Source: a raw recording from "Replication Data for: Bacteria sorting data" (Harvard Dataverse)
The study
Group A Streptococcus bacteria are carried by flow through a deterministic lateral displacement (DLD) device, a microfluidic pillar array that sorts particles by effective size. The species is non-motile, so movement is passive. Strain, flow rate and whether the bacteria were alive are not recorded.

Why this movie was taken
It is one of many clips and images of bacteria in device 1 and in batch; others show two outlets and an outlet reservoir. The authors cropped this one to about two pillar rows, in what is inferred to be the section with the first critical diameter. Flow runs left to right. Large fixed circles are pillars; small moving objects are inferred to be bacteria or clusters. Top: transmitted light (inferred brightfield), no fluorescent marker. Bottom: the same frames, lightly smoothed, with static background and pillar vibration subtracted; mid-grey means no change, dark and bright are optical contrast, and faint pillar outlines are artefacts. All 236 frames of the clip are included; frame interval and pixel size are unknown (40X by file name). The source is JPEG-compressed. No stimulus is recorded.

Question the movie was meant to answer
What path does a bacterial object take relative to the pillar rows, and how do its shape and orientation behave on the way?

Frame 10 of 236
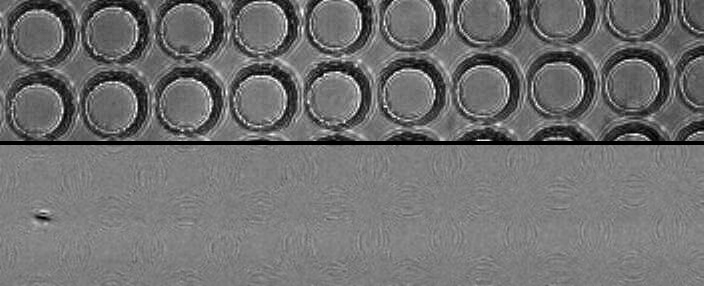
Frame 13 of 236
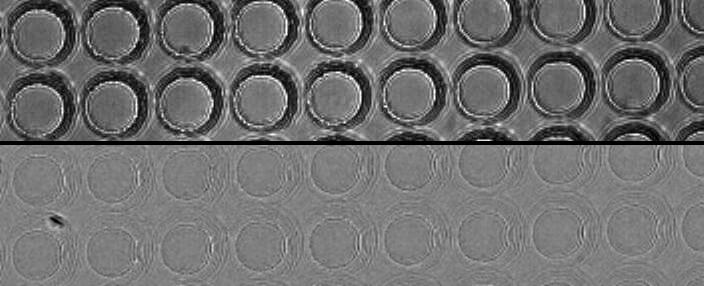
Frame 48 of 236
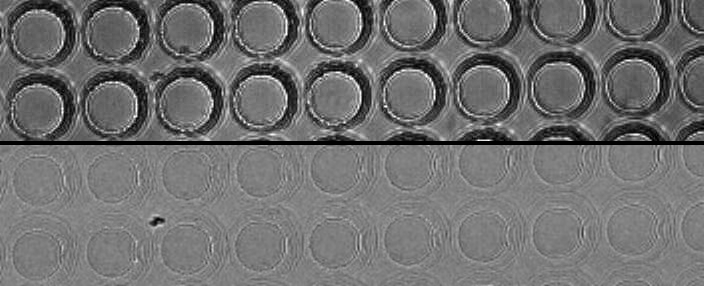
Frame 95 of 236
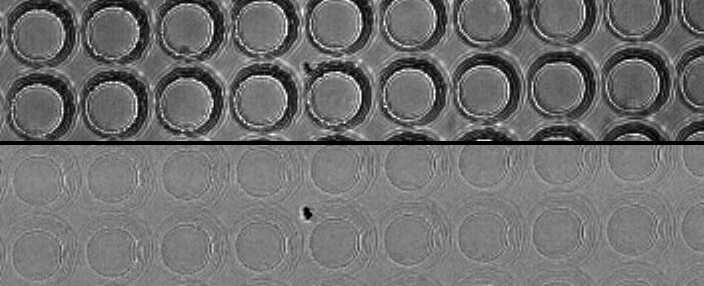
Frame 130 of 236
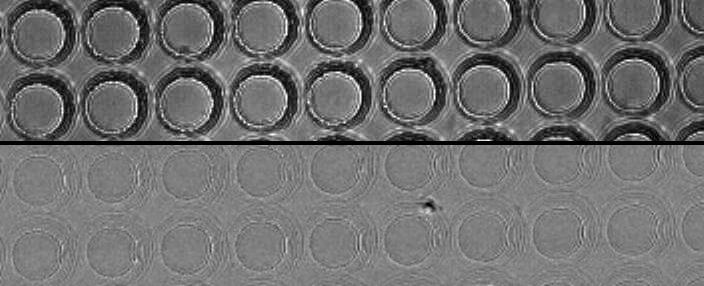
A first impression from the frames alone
The object is displaced along the row while its centre stays near mid-gap and never hugs a pillar. Seen: the object's centre returns to about mid-gap at nine crests while the row rises about a third of its spacing, and clear fluid is visible between body and pillar. Established: in the classical picture, a bumped body has its centre about one effective radius from the post, while a body further out drifts toward the posts until it is bumped or crosses. Inference: contact with the visible pillar edge does not explain this path. The local flow may follow the rows, an orientation-dependent or wall-related drift may restore the height, or the dark pillar rims may hide the true wall or a wider pillar base.

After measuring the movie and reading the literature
Mid-gap passage looks like ordinary bumping; wall uncertain
A bacterial cluster looks as if it is carried sideways while floating midway between pillars, but at all nine pillars its path dips far too deeply for a mid-gap course and fits ordinary bumping along the lower pillars, although no simple model yet places the pillar wall consistently.

A cluster of Group A Streptococcus is carried past nine pillars without changing lane. The first reader noticed that its centre passes each lower pillar about midway across the gap, and argued that contact with the visible pillar edge could not be what displaces it.

The simplest model does not fully account for the picture either. I let a disc bump along hard pillars in computed two-dimensional flow. A wall at the inner bright ring reproduces the depth and speed of the undulation (dip 10.4 px, ratio 2.73; observed 10.4 and 2.75) but puts the crest at 28.7 px instead of 35.4; wider walls give the right height and too shallow a dip. So the true wall is not located, and an apparent upward shift of several pixels is unexplained. Taper, refraction by the pillar or partial hiding over the dark rim could cause it; none can be tested here.

The position is real but depends on which edge is used. Between inner rings the centroid is at 0.47-0.57 of the gap at nine of nine crests; against the outer border of the dark rim it is within 2.3 px of the lower pillar at nine of nine. There is no clear fluid beneath it in the frames checked: its dark image runs on over the rim.

The path is more telling. Mid-gap fluid should travel almost straight, dipping at most 0.9 px. The object dips 8.6-12.5 px at nine of nine pillars, without averaging. With height left free, each descent fits a streamline at 0.13-0.20 of the gap from the lower pillar, nine of nine. It also arrives at each pillar lower than that streamline, nine of nine, and leaves at the same height. It is therefore lifted each time, if the mean flow is perpendicular to the pillar columns, as I assumed. That the lift is contact is inference. It matches published locked-mode behaviour (PMC4985627), and the authors label the clip 'displaced'.

The close path is not general. It is seen in two of the four objects: here and in other3 (six of six pillars). In other4 and other2 the fitted position is mostly farther out, perhaps because those objects are larger.

One faint speck stays in the lane too, losing 0.18 px per pillar relative to the object instead of about 4.2. If it were well below the critical size, the flow itself would follow the rows. Its size and depth are unknown.

I conclude that a mid-gap course is very unlikely and ordinary bumping most likely, at about 65%. The first reader's own alternative, a hidden wall, remains open. Nothing here needs a new mechanism.

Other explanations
1. True mid-gap displacement: about 5%. For: 0.47-0.57 of the inner-ring gap at 9 of 9 crests. Against: dip 8.6-12.5 px at 9 of 9 versus at most 0.9 px predicted.

2. Local flow follows the rows, no bumping: about 10%. For: one faint speck keeps the lane over 3.6 pillars, changing -0.18 px per pillar relative to the object, where a mid-lane tracer would lose about 4.2. Against: lift is needed at 9 of 9 pillars under a tilted-flow model, but that model assumes mean flow perpendicular to the pillar columns, so it does not independently exclude this rival. The speck's size and depth are unknown. The needed test, several in-focus sub-critical tracers, cannot be run here.

3. Orientation- or wall-driven recovery of height: about 8%. The angle changes along the way. A nearly round object (other4) is displaced too. Not separately testable.

4. Unresolved mixture, including 3D wall taper, image shift by the pillar, or depth of the object: about 12%. It would explain the 3-7 px offset; no depth data exist.

Contributor to any of these: partial hiding of the body over the dark rim pushes the measured centre away from the pillar, probably a pixel or two (inferred).

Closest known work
Nearest: PMC4985627 (opened by passages). Particles in locked mode move along a column of obstacles because irreversible collisions give the same outgoing offset each time; reversible passages are fore-aft symmetric with no net displacement. Same: constant height leaving each pillar and a lift at each. Differs: gravity-driven millimetre spheres. Left as new: only a bacterial example; no new mechanism.
PMC5052630 (opened by passages): displacement and zigzag modes, critical radius from particle-free streamlines, anisotropic cells with changing effective radius. Differs: red cells.
PMC13118485 (opened by passages): microsphere clusters in DLD; cites Akbari et al. 2026, 'Size-based sorting of dynamic bacterial clusters', not opened. Differs: N = 60 device, outlet statistics.
PMC11853672 (opened by passages): review, large particles repeatedly collide with pillars and follow the tilt.

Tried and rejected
Claim of a wall at 29-33 px: withdrawn after the disc model. Automatic linking of specks gave one track in the main clip; the path from dynamic programming has low z in places and is weak evidence. Free circle fits to the path were unstable, 68 to over 45,000 px. Absence of specks inside the rim was not used, since they may be invisible over it. Brinkman drag (H = 60 px) hardly changed the streamlines. The point-tracer speed ratio over-predicts (3.2 at R 25, 4.6 at R 31, observed 2.75). Averaging: the nine-pillar fold did not create the result, which holds pillar by pillar. Background subtraction and the dark rim can bias crest height and crest brightness, and the crop excludes neighbouring lanes; pore depth is measured away from most of the dark rim. JPEG noise and lattice rounding (0.5-1 px) are small beside the dip.

